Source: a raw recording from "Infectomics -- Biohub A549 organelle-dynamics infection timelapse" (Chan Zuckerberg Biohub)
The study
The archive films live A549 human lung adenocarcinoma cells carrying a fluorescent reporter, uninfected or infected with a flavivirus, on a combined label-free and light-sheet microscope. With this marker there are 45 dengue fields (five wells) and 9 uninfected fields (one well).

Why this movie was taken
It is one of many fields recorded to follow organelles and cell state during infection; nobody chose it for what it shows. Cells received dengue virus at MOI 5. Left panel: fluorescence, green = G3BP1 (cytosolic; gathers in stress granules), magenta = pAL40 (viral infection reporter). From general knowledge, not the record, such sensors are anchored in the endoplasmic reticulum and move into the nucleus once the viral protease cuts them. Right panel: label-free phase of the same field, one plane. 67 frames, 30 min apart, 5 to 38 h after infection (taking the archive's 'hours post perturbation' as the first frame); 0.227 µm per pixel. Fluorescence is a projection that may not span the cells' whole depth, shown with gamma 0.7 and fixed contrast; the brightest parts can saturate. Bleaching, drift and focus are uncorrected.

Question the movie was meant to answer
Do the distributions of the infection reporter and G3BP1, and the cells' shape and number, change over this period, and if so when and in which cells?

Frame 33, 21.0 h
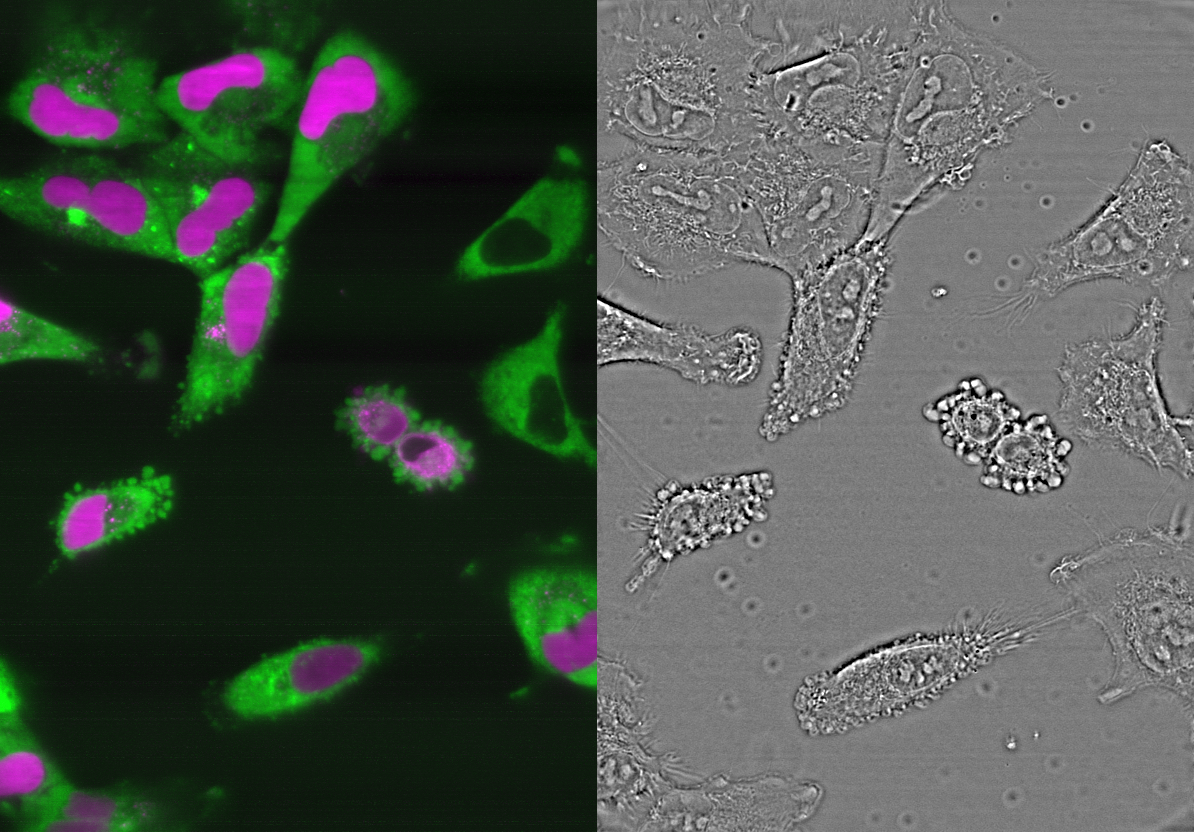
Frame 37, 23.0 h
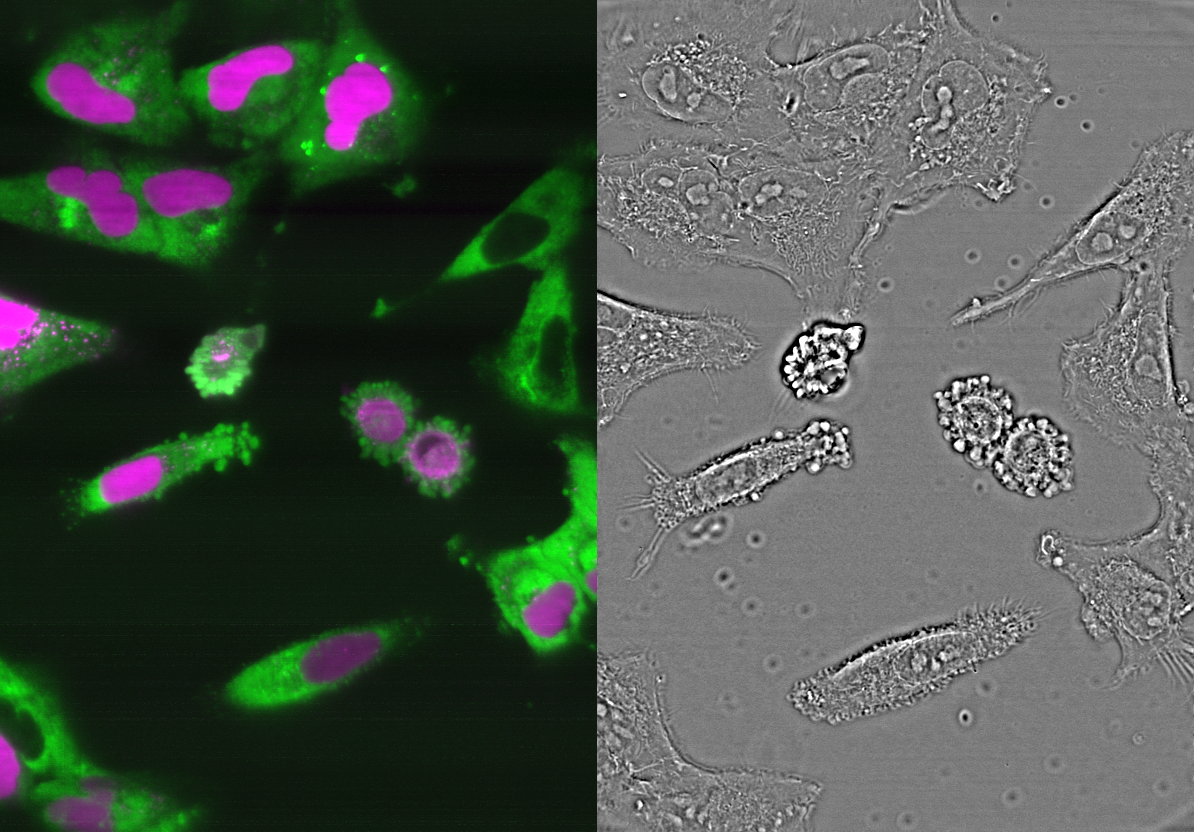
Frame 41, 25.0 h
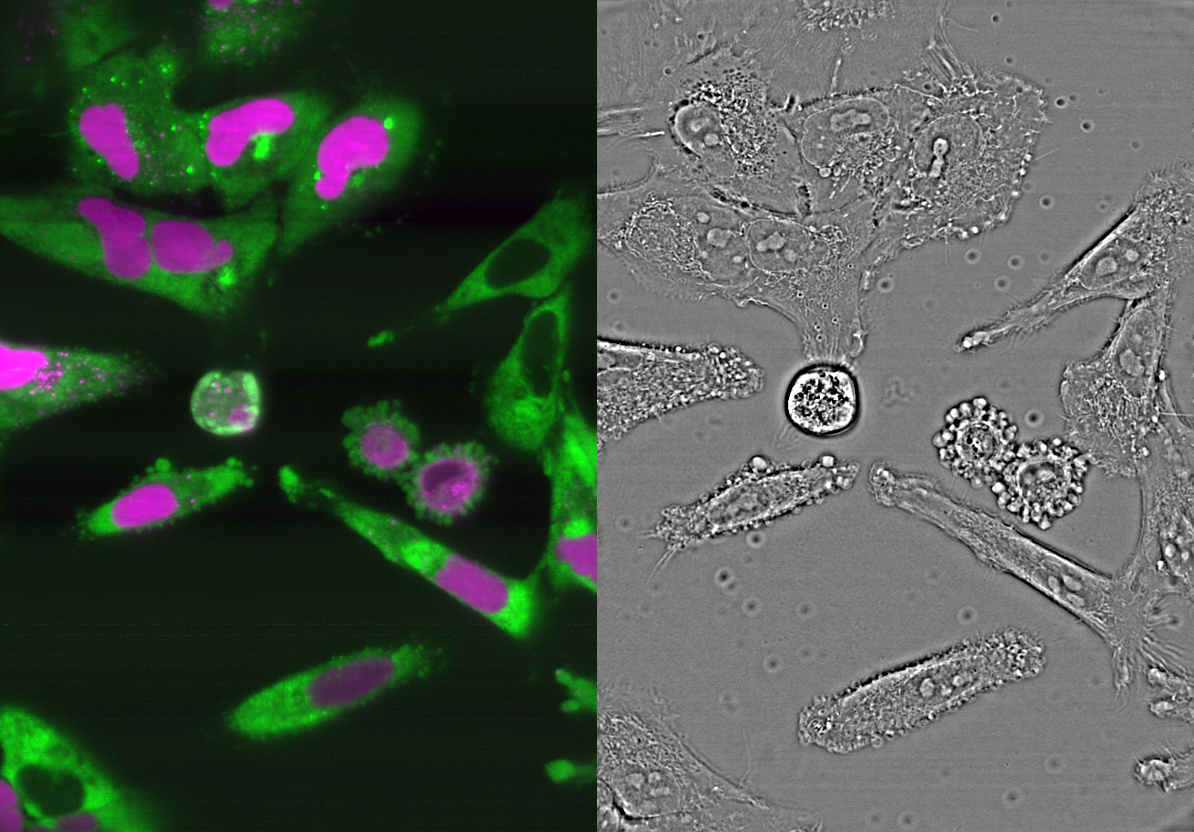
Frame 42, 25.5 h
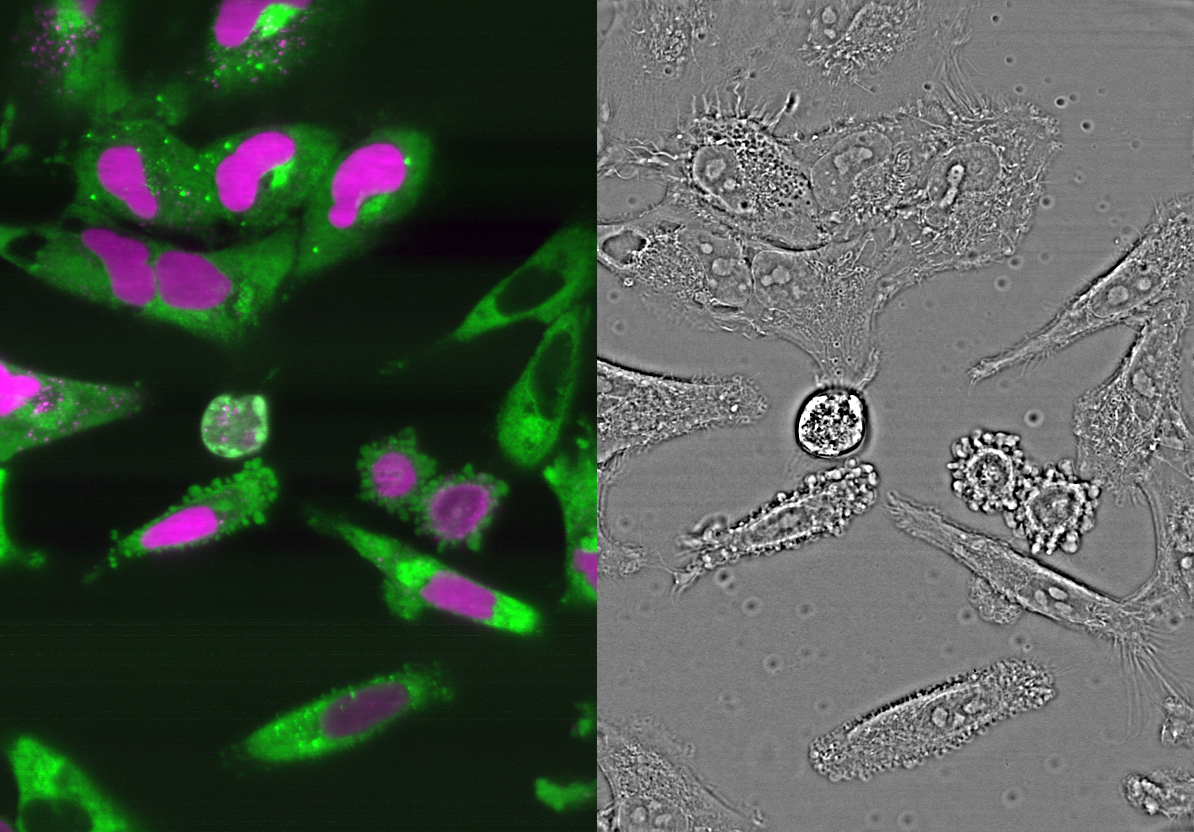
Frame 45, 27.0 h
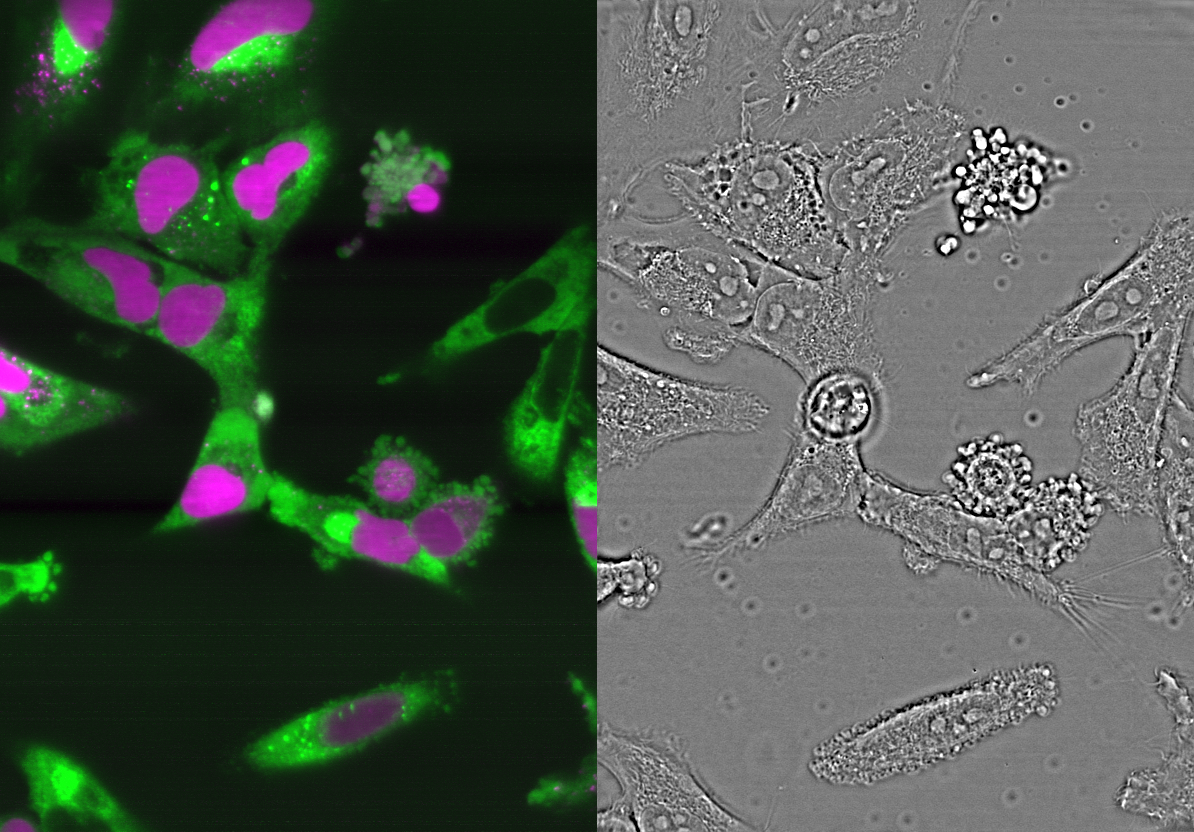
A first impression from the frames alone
Single reporter cells condense, dissolve and re-form G3BP1 several times. Seen: the right-hand lower-pair cell makes small bodies at 20 h, gathers them into a nuclear-waist clump that loosens by 25.5 h, makes new bodies at 28-29.5 h, nearly clears them by 30.5-31 h, and makes bodies again from 35 h. The upper-middle cell has a clump at about 25 h, loses it by 26.5 h, makes bodies at 31.5 h and keeps some from 34 h on. Established: oscillating stress granules, driven by PKR and eIF2alpha phosphatase feedback, are known for hepatitis C virus. Flaviviruses are usually described as suppressing granules. Inference: these cells may cycle between translation arrest and recovery, with intervals of several hours, rather than being permanently blocked.

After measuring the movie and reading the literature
Stress-protein clumps come and go in dengue cells
In two dengue-infected lung cells of one field, a stress protein gathered into small bodies, largely dispersed, and gathered again hours later; why this happens, and whether protein production follows it, was not tested.

What is missing comes first: nothing recorded here reports translation, eIF2alpha, body composition or depth, so the proposed cycle of translation arrest and recovery is untested.

The observation itself holds in 2 of 2 named cells, both in one field. In the right-hand lower-pair cell, G3BP1 goes from 1 detected spot at 19.5 h to 10 at 20 h. The bodies gather into a clump in the nuclear notch, and by 26.5 h neither clump nor dots remain (1 spot; brightest pixels 1.7 times the median). At 28.5 h there are 12 spots (3.3 times). A partial trough at 30-32 h keeps a few bright bodies, and a third, weaker rise follows (9 spots, 4.1 times at 35.5 h). The upper-middle cell, judged by eye, has a clump that fades slowly, leaving a remnant, then fills with small bodies in one step at 31.5 h.

The measurement has limits. A B2 cell that looks clear still scores 0-8 spots, which overlaps the third round's counts; that round rests on brightness and eye, and one of its frames (60) fails on brightness. Outlines were drawn by hand with the images in view.

Projection could contribute. The projection may not span the cell, and the field jumps about 15 µm at 25-26 h, as the first clearing occurs; a B2 cell moves at the same time. Neighbouring bodies stay sharp across the jump, so general defocus is unlikely, but a single cell's bodies leaving the depth is not excluded. No averaging across cells or selected frames underlies the series: consecutive frames were viewed.

In 3 of 3 other dengue movies bodies form and fade at different times; in 0 of 2 uninfected movies are they seen. Return after clearing was shown in 0 of those 3, though cells there were not all tracked. Late spot density is 38-117 per 100,000 px in dengue and 18-32 in uninfected, but early dengue fields already reach 56, and all controls share one well.

Stress granules are one reading. A549 cells are also reported to make RNase L bodies in response to dsRNA, and part of the change here is relocation between dots and clump.

The nearest paper opened, Roth et al. 2017 (PMC5225315), says that dengue had earlier been found to induce 'few sporadically oscillating SGs' in Huh7 cells, and describes translation repression as uncoupled from granules. The 2012 paper it cites could not be opened. What is left is a two-cell A549 example with the reporter already nuclear and gathering at the notch: a modest new case of a known kind.

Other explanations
1. Bodies leave and re-enter the projected depth. For: the projection may not span the cell, and the jump at frames 41-43 covers R's first clearing and the clump-to-dots change in a B2 cell, which moves about 60 px at the same time. Against: other cells' bodies stay sharp across it; later changes miss it; dots appear cell-wide in one step. About 15-20%; not excluded without z-stacks.
2. Relocation (dots drawn to the notch and redispersed) within one long condensation. For: dots to clump in R, clump to scattered dots between frames 40 and 42 in B2. Against: R at frame 44 has neither. About 20% as the main account.
3. RNase L-dependent bodies or condensates of viral RNA rather than stress granules. For: wild-type A549 are reported to make small round RNase L bodies in response to dsRNA. No markers here. About 40%; compatible with recurrence but not with the proposed PKR/GADD34 cycle.
4. Notch clump is a different object from the dots. For: different shape and place, some persist for hours (top cell). Against: dots appear to feed it in R. About 35%.
5. Plate disturbance as a trigger. For: simultaneous jump in two wells. Against: onsets differ (A3 about frame 28, main 31, B2 33, B1 39), uninfected fields show no response in sampled frames. About 10%.
6. Reporter bleed-through. Spots with local magenta contrast were excluded. About 3%.

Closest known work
Nearest opened: PMC5225315 (Roth et al. 2017; passages opened). It says the group 'found previously that infection of Huh7 cells with DENV induced few sporadically oscillating SGs', citing a 2012 paper; its own fixed Huh7 cells showed none, and dengue attenuated arsenite-induced granules. It treats dengue's translation repression as uncoupled from granules and eIF2alpha. Same: dengue, sporadic recurring granules. Left as new: a per-cell time course in two A549 cells, with the reporter already nuclear, and gathering at the nuclear notch between rounds.
- PMC3873964 (Ruggieri et al. 2012, 'Dynamic oscillation of translation and stress granule formation mark the cellular response to virus infection'): not in the open collection, so not read; it may already show this.
- PMC10830107 (passages opened): A549 make RNase L bodies in response to dsRNA. No repeated assembly in the passages read.
- PMC13497286 (passages opened): live G3BP1-GFP imaging in coronavirus and alphavirus infection; granules form and dissolve, field averages.
- PMC6613768, PMC8857493, PMC6399301: abstracts only, not opened.

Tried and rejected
- Automatic cell outlines and top-hat counts: touching nuclei fused and neighbours entered.
- All-frame field count: no output; replaced by every sixth frame.
- First spot detector marked nuclear rims; the revised one still gives 0-8 spots in a cell that looks clear. My earlier estimate of 1-4 was too low.
- Clump area as a measure: does not discriminate.
- Recurrence in B2 from 14-18 spots at frames 65-66: vacuole walls.
- Periodic oscillation: not supported by two cells and at most three rounds.
- Not run: complete tracking of all cells, blind scoring, z-stacks, translation readout.

